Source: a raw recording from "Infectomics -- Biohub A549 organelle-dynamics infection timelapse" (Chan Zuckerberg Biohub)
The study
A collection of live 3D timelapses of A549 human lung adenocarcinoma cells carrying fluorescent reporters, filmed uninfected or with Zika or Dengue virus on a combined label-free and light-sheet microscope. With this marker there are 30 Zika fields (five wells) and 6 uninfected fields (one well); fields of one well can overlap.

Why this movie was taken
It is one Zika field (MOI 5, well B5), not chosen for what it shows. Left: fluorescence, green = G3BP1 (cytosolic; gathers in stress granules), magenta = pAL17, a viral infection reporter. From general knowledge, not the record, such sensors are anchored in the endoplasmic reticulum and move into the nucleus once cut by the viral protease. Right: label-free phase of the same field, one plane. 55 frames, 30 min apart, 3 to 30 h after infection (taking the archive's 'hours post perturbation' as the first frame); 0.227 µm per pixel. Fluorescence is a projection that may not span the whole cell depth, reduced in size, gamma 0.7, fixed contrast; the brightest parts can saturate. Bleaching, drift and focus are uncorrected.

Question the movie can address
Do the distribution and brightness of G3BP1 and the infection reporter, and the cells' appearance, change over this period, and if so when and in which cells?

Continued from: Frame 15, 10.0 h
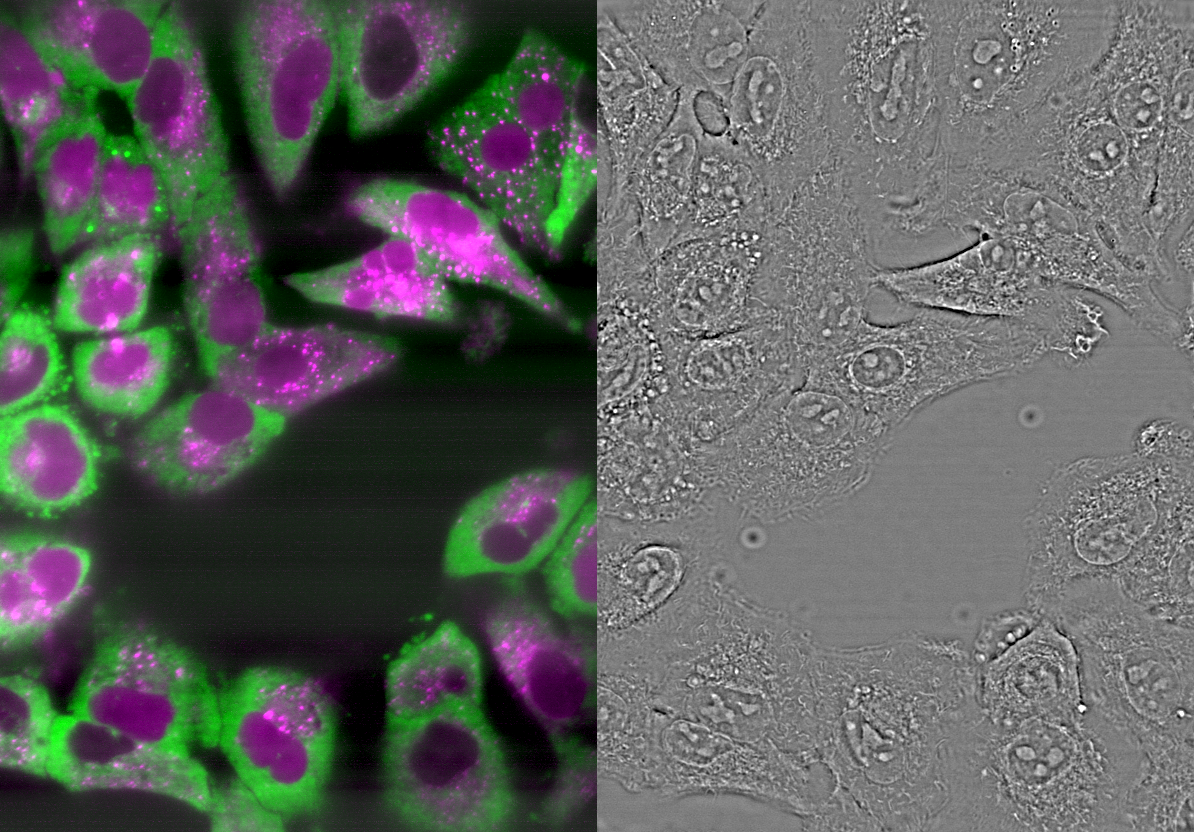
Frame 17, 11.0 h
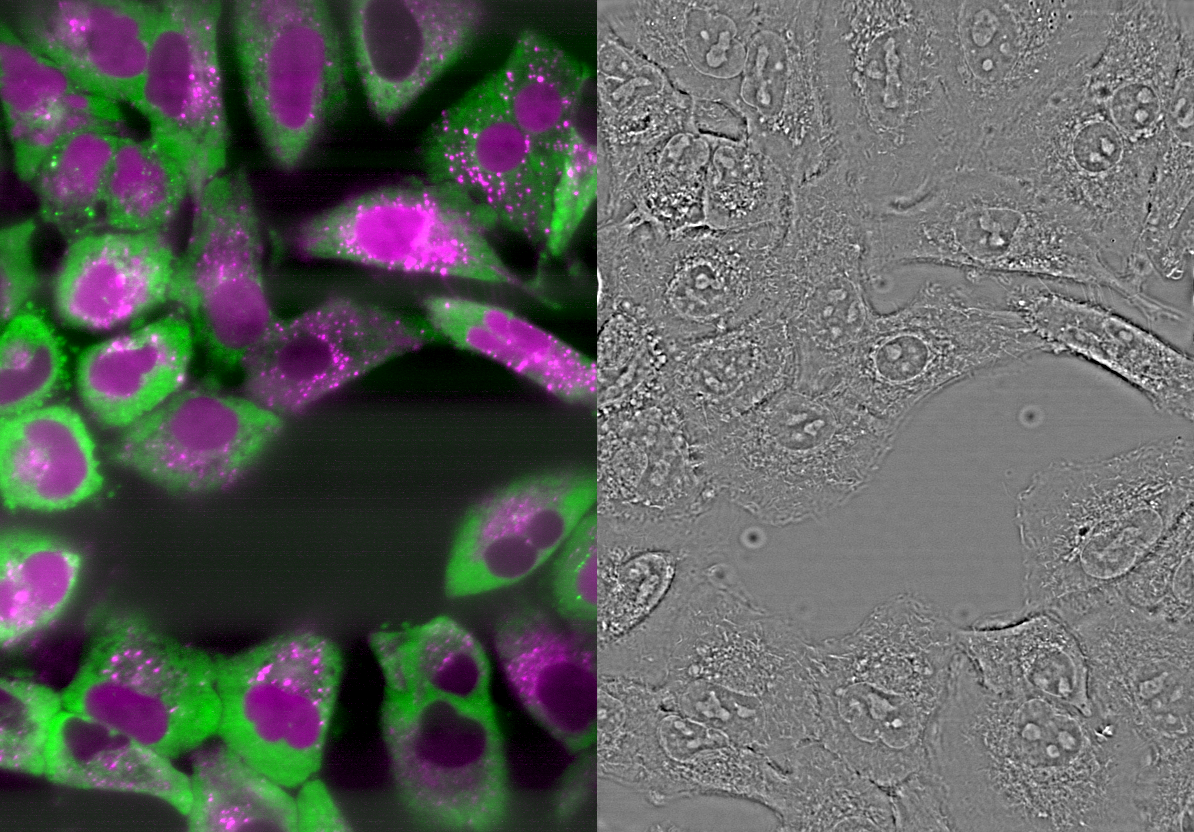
Viral protease activity now probably shows in several cells at once. In the strongest sensor expressor, the nucleus at 10.0 h is plainly dimmer than the sensor mass beside it. It brightens through 10.5 h and by 11.0 h is about half as bright again, approaching that mass, with bright puncta still in the cytoplasm. Released sensor entering the nucleus would do this. So could sensor-laden membrane sliding over the nucleus as the cell reshapes, so persistence in a well-spread cell would favour cleavage. The more weakly expressing tall-nucleus cell and a neighbour at the upper left gain about a fifth to a quarter in the same hour, and their nuclei already exceed their cytoplasm, with no overlying sensor mass to confuse the reading.

The strong expressor's probable sister offers no matching support: it pulls away and elongates along the open gap, while its several rounded nuclear compartments stay dimmer than the brightest puncta. Their survival through this shape change favours a lobed or multinucleate state over transient crowding.

The upper-left sisters' few large G3BP1 foci give way to smaller but more numerous ones, roughly twice as many by 11.0 h, some over the cell body. That fits new condensates better than shrinking blebs. G3BP1 elsewhere stays diffuse.

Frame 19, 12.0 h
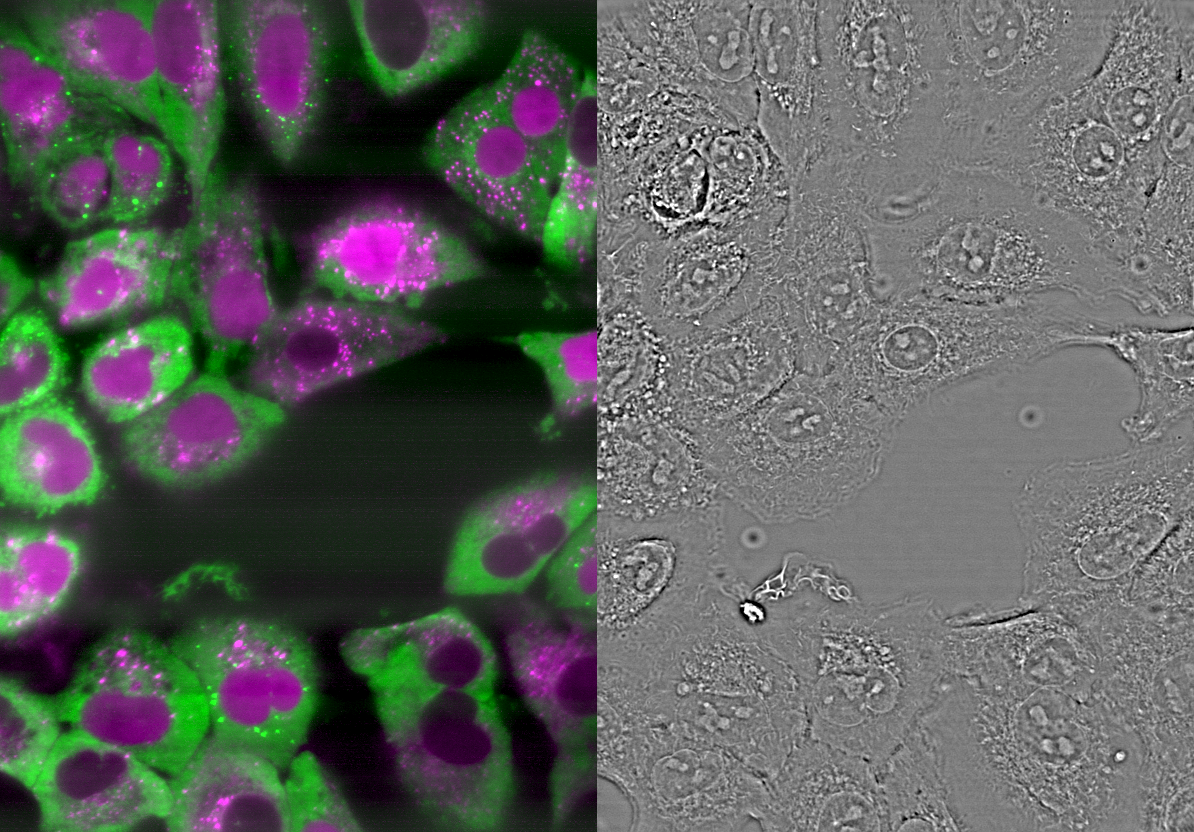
Cytoplasmic G3BP1 foci now appear in several cells, the best candidates so far for stress granules. The tall-nucleus cell along the upper edge goes from none to about twenty between 11.5 and 12.0 h, and one of the lower cells gains them around its two-lobed nucleus in the same half hour. Those in the upper-left sisters keep multiplying. Foci inside well-spread cytoplasm are harder to explain as blebs. In A549 cells, viral double-stranded RNA can stall translation through PKR, but it can also activate RNase L, which yields smaller, rounder G3BP1 bodies that are not true stress granules (PMC10830107). No cause is shown here.

The upper-left sisters also become vacuolated. From 11.5 h clear, phase-rimmed spaces that lack G3BP1 open around the left sister's nucleus, and by 12.0 h one separates the pair. Zika is known to swell the endoplasmic reticulum into such vacuoles (PMC6971992), though their origin here is not shown.

The strongest sensor expressor keeps a bright nucleus for an hour as its margin spreads and its puncta scatter, which strengthens the case for cleavage. Nuclei at the left also continue to gain sensor, while the slender central cell and the lower-right cells stay dim. The probable sister's nuclear signal, partly out of the field, also looks brighter. A G3BP1-positive remnant appears in the gap, probably shed cell material.

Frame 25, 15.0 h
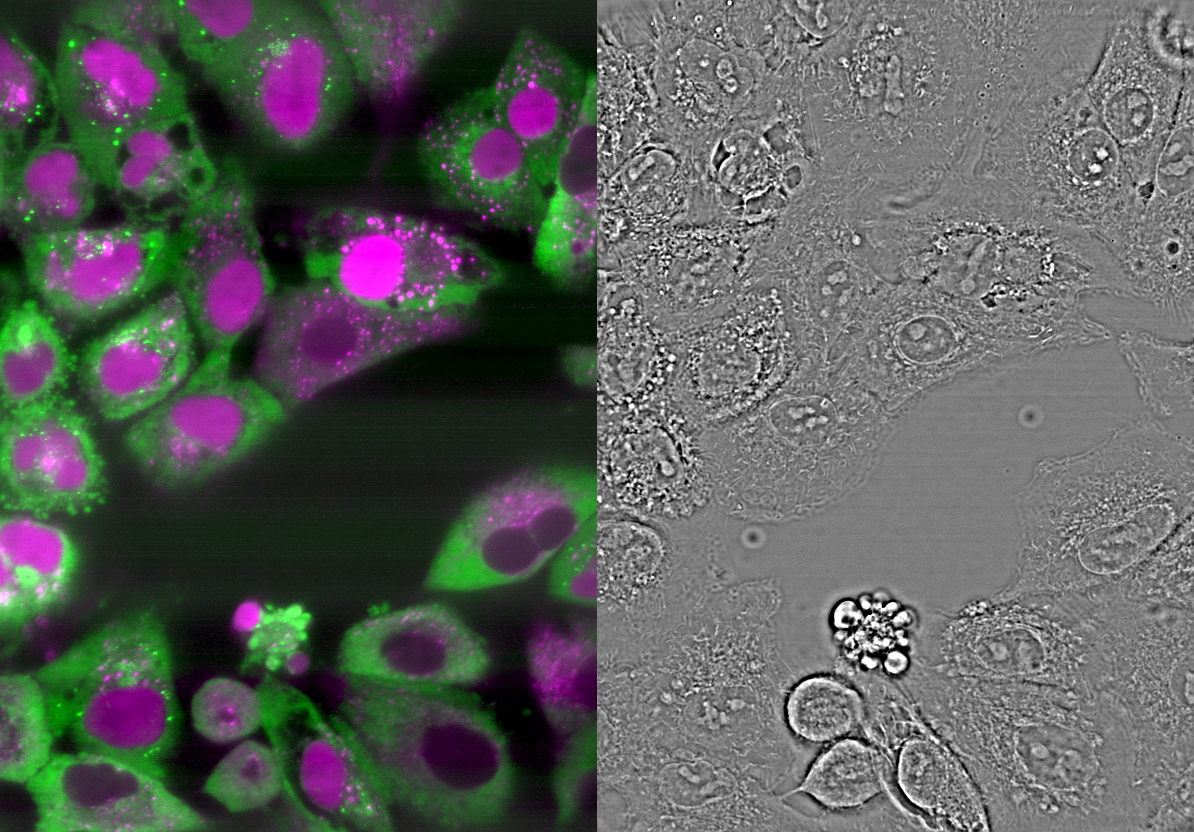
One sensor-bright cell dies, while nuclear sensor, G3BP1 foci and vacuoles build up in its living neighbours. The lower cell with the two-lobed nucleus loses its scattered foci by 13.0 h while a G3BP1 patch grows in its nuclear cleft. By 13.5 h it has collapsed into blebs around a condensed, sensor-rich remnant, an abrupt, apoptosis-like end. Its left neighbour forms a similar patch from 13.5 h, yet stays attached as this loosens into foci by 15.0 h.

Similar patches appear in left-edge cells and the tall-nucleus upper cell. In other cells Zika replication membranes converge beside the nucleus (PMC10754076) and G3BP1 colocalises with viral double-stranded RNA (PMC6613768), so these may be replication sites. The clefts themselves prove little, since lobed nuclei are common in uninfected cells of this line. Scattered foci persist in the tall-nucleus cell and the upper-left sisters, and new ones fill the two left-hand daughters born at 9.5 h, so only the dying cell lost them.

Nuclei across the left and upper side fill steadily with sensor as their cytoplasm dims, and large puncta ring the strongest expressor's bright nucleus. Both favour cleavage in many cells. The upper-left sisters' G3BP1-free spaces enlarge into several vacuoles. Meanwhile, a cell beside the corpse loses its nuclear outline at 14.5 h and becomes two round cells by 15.0 h, probably through mitosis.

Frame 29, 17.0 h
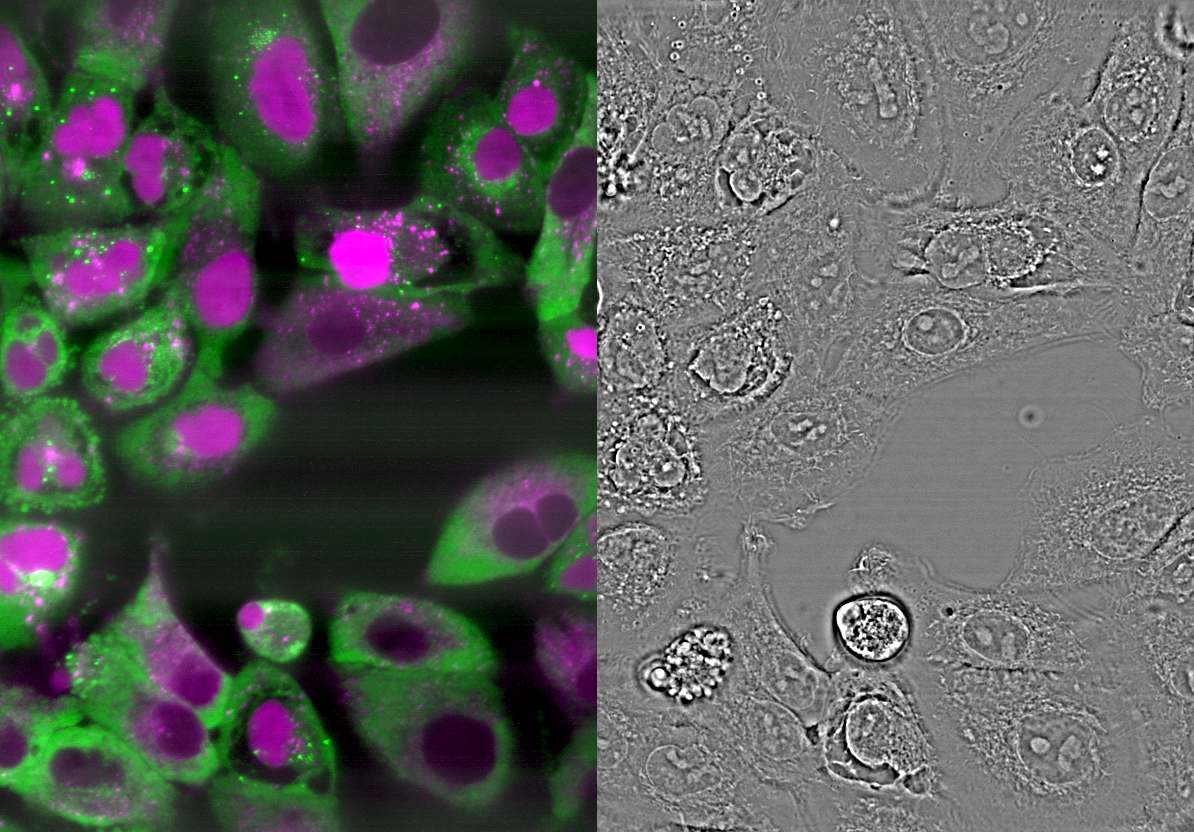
Cell death spreads while nearby cells keep respreading after mitosis. The lower-left cell's nucleus becomes lobed at 15.5 h, and sharp G3BP1 foci persist beside it at 16.0 h. By 16.5 h the whole cell has collapsed into blebs, about three hours after its perinuclear patch appeared. The left of the two vacuolated upper-left sisters, with a bright nucleus and foci, goes the same way, replaced by a blebbing body at 16.0 h. The first corpse draws in its blebs and becomes a smooth, refractile sphere, so it does not disintegrate at once.

The two round cells flatten by 15.5 h with nuclei dimmer than their sensor-rich cytoplasm, as expected if they carry little protease activity. All three dead cells had nuclei brighter than their cytoplasm, which links death loosely to cleavage.

The surviving upper-left sister now carries a full ring of phase-bounded vacuoles around its nucleus, a stage its dead sister may have passed through. Several left-side survivors keep indented nuclei with G3BP1 foci in the clefts, which crowding by replication membranes could produce, although uninfected cells of this line have lobed nuclei too. Beside the first corpse, an elongated cell becomes compact, with G3BP1-poor spaces around its nucleus; Zika-induced vacuolation is possible.

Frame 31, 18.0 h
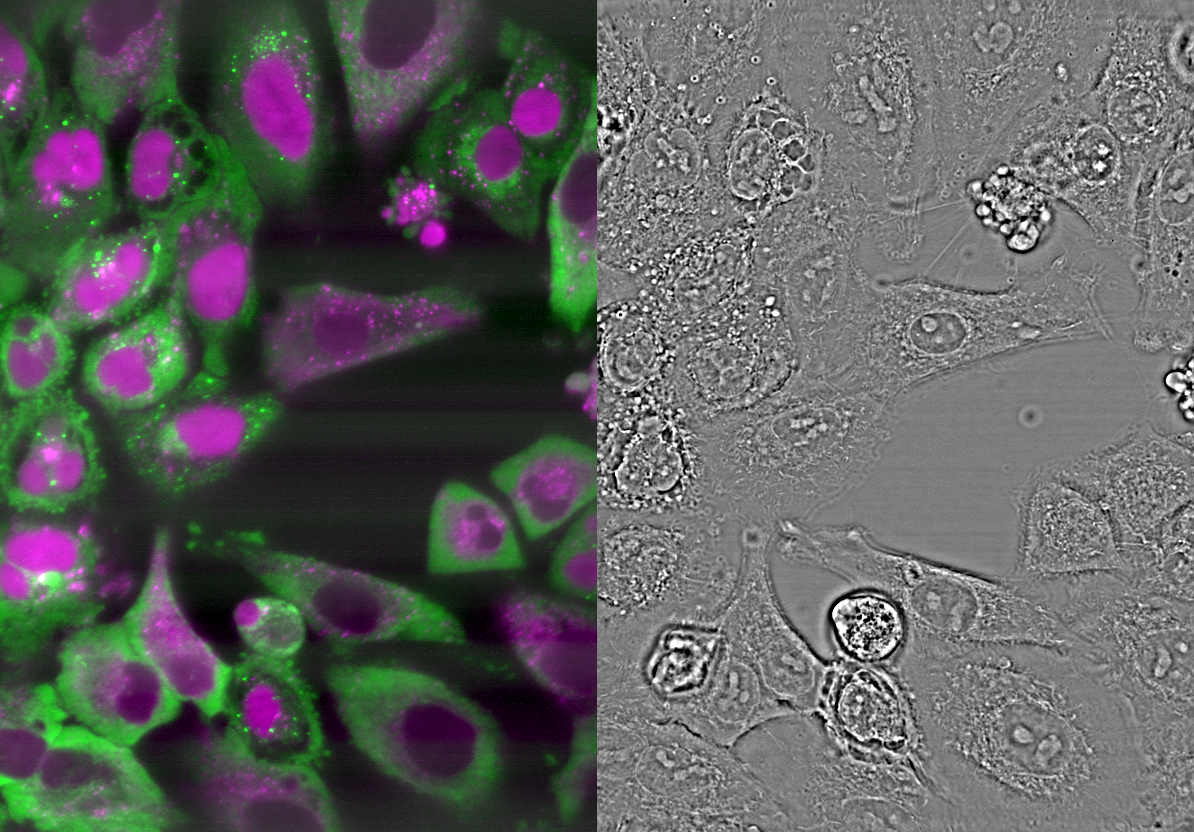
Death is confined so far to cells with sensor-bright nuclei, yet most such cells are still alive and spread, while dim-nucleus cells still divide and move. The strongest expressor keeps its bright, sharply bounded nucleus and a few G3BP1 foci until 17.5 h, beside a clear space that lacks G3BP1. By 18.0 h it has collapsed into blebs around a condensed sensor-rich ball, an apoptosis-like death about seven hours after its nucleus began to brighten. Another sensor-bright cell at the right edge withdraws by 17.5 h, and a blebbing body appears there by 18.0 h. In contrast, the tall-nucleus upper cell and the smooth-G3BP1 cell between the left group and the gap keep nuclei roughly three times brighter than their cytoplasm and look intact.

Across the gap, a binucleate cell with dim nuclei rounds up at 17.5 h and becomes two daughters by 18.0 h. One has several nuclear compartments, probably from uneven chromosome segregation. Their G3BP1 is smooth.

G3BP1 foci newly scatter through the bright-nucleus cell left of the gap and stay numerous in the tall-nucleus upper cell. The surviving upper-left sister keeps its cluster of large, phase-rimmed vacuoles beside its nucleus, strengthening the case for Zika-induced vacuolation over a passing shape change. The link to infection remains correlative.

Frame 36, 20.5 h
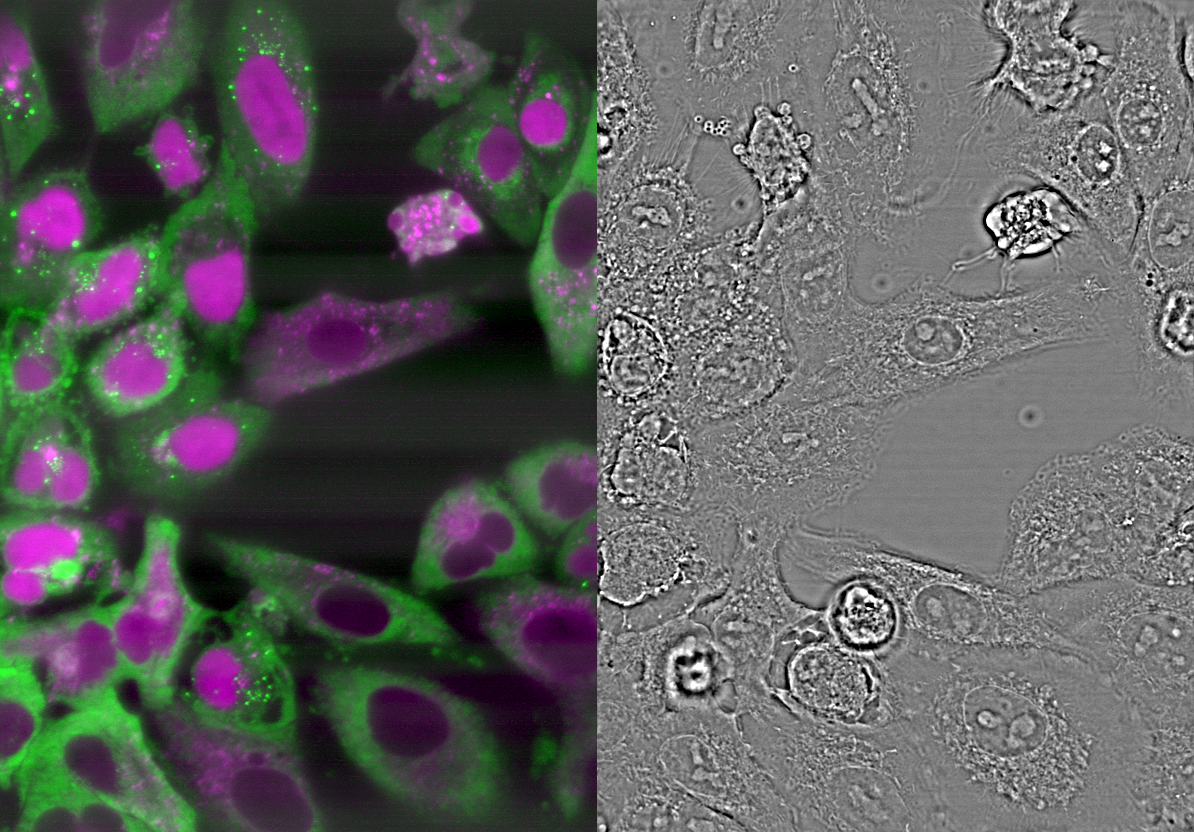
Death now reaches the vacuolated upper-left cell, while a cell with dim nuclear sensor goes on to divide. The vacuolated cell keeps its large compartments to about 19.5 h, then shrinks into a blebbed body around a sensor-bright nucleus by 20.5 h, so vacuolation preceded collapse here by hours. The large upper-edge cell still has a dim nucleus at 20.0 h, but its nuclear outline has gone from phase. By 20.5 h it has drawn up into an hourglass held by retraction fibres, with sensor puncta flanking a bar that excludes it and small blebs at one end. That is the expected look of late mitosis and not of death, so dim-nucleus cells remain able to divide.

The first corpse abruptly loses most fluorescence between 19.0 and 19.5 h while remaining in phase, probably through membrane rupture and leakage, as uncleared apoptotic cells often undergo.

G3BP1 foci diverge: they thin out left of the gap after 18.5 h but persist beside the nucleus of the first corpse's neighbour. That neighbour's G3BP1-poor spaces largely disappear at 19.0 h and then return, suggesting reversible reshaping rather than steady vacuolation.

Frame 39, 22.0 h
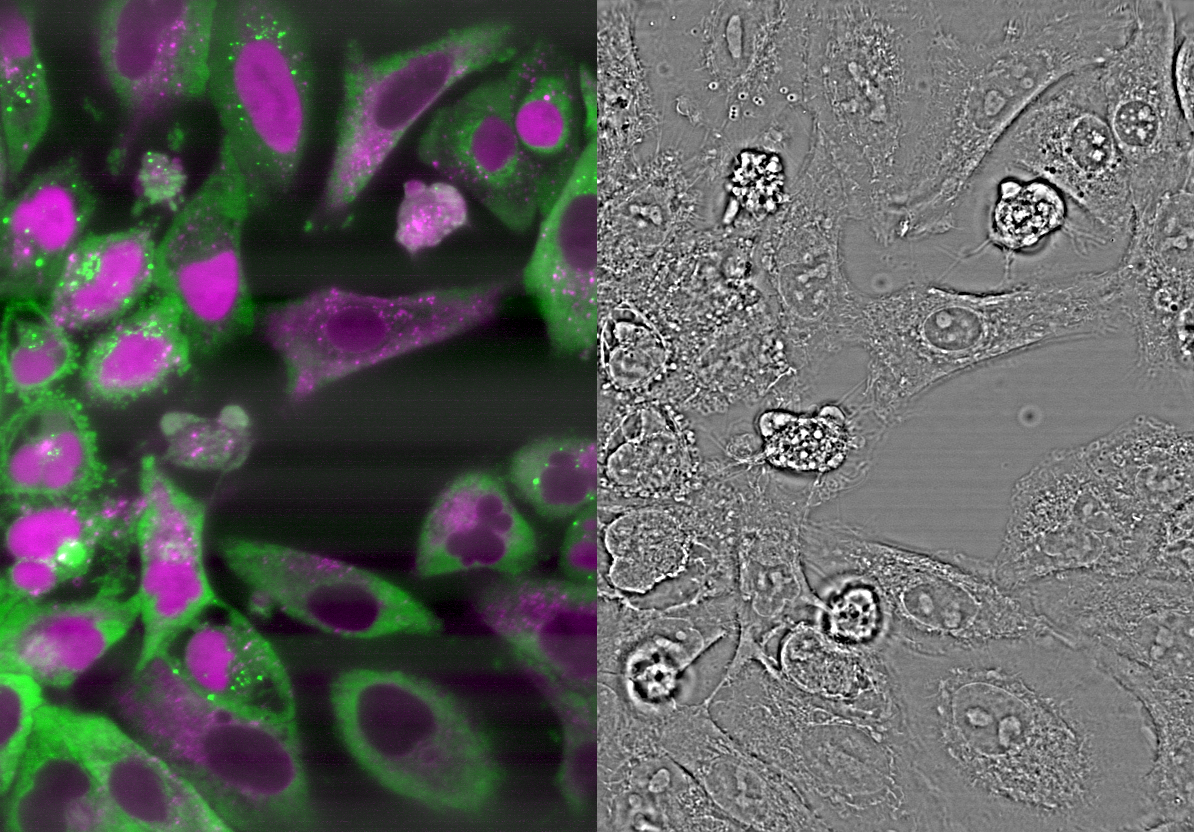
Viral protease activity now probably reaches two more cells. The slender cell and its left neighbour, beside the first corpse and possibly the sisters from 15.0 h, have fairly dim nuclei at 20.5 h. Both nuclei brighten stepwise, by about 60% and 35% respectively, and exceed most of their cytoplasm by 22.0 h. Parallel gain in attached cells, while other nearby nuclei stay dim, favours cleavage over overlying membrane; their G3BP1 remains smooth, so stress granules are not needed for this step.

The bright-nucleus cell left of the gap collapses into blebs by 21.0 h. Its compact sensor-rich ball is gone by 21.5 h, and the upper-left corpse also loses most sensor by 21.0 h, suggesting rapid membrane failure.

The dividing upper-edge cell completes mitosis: at 21.0 h a flattened cell with a re-formed, dim nucleus occupies its place, and a second nucleus lies at the very edge of the field. Division of a dim-nucleus cell this late fits little or no infection in it.

On the left, one perinuclear G3BP1 patch becomes a compact, rounded mass.

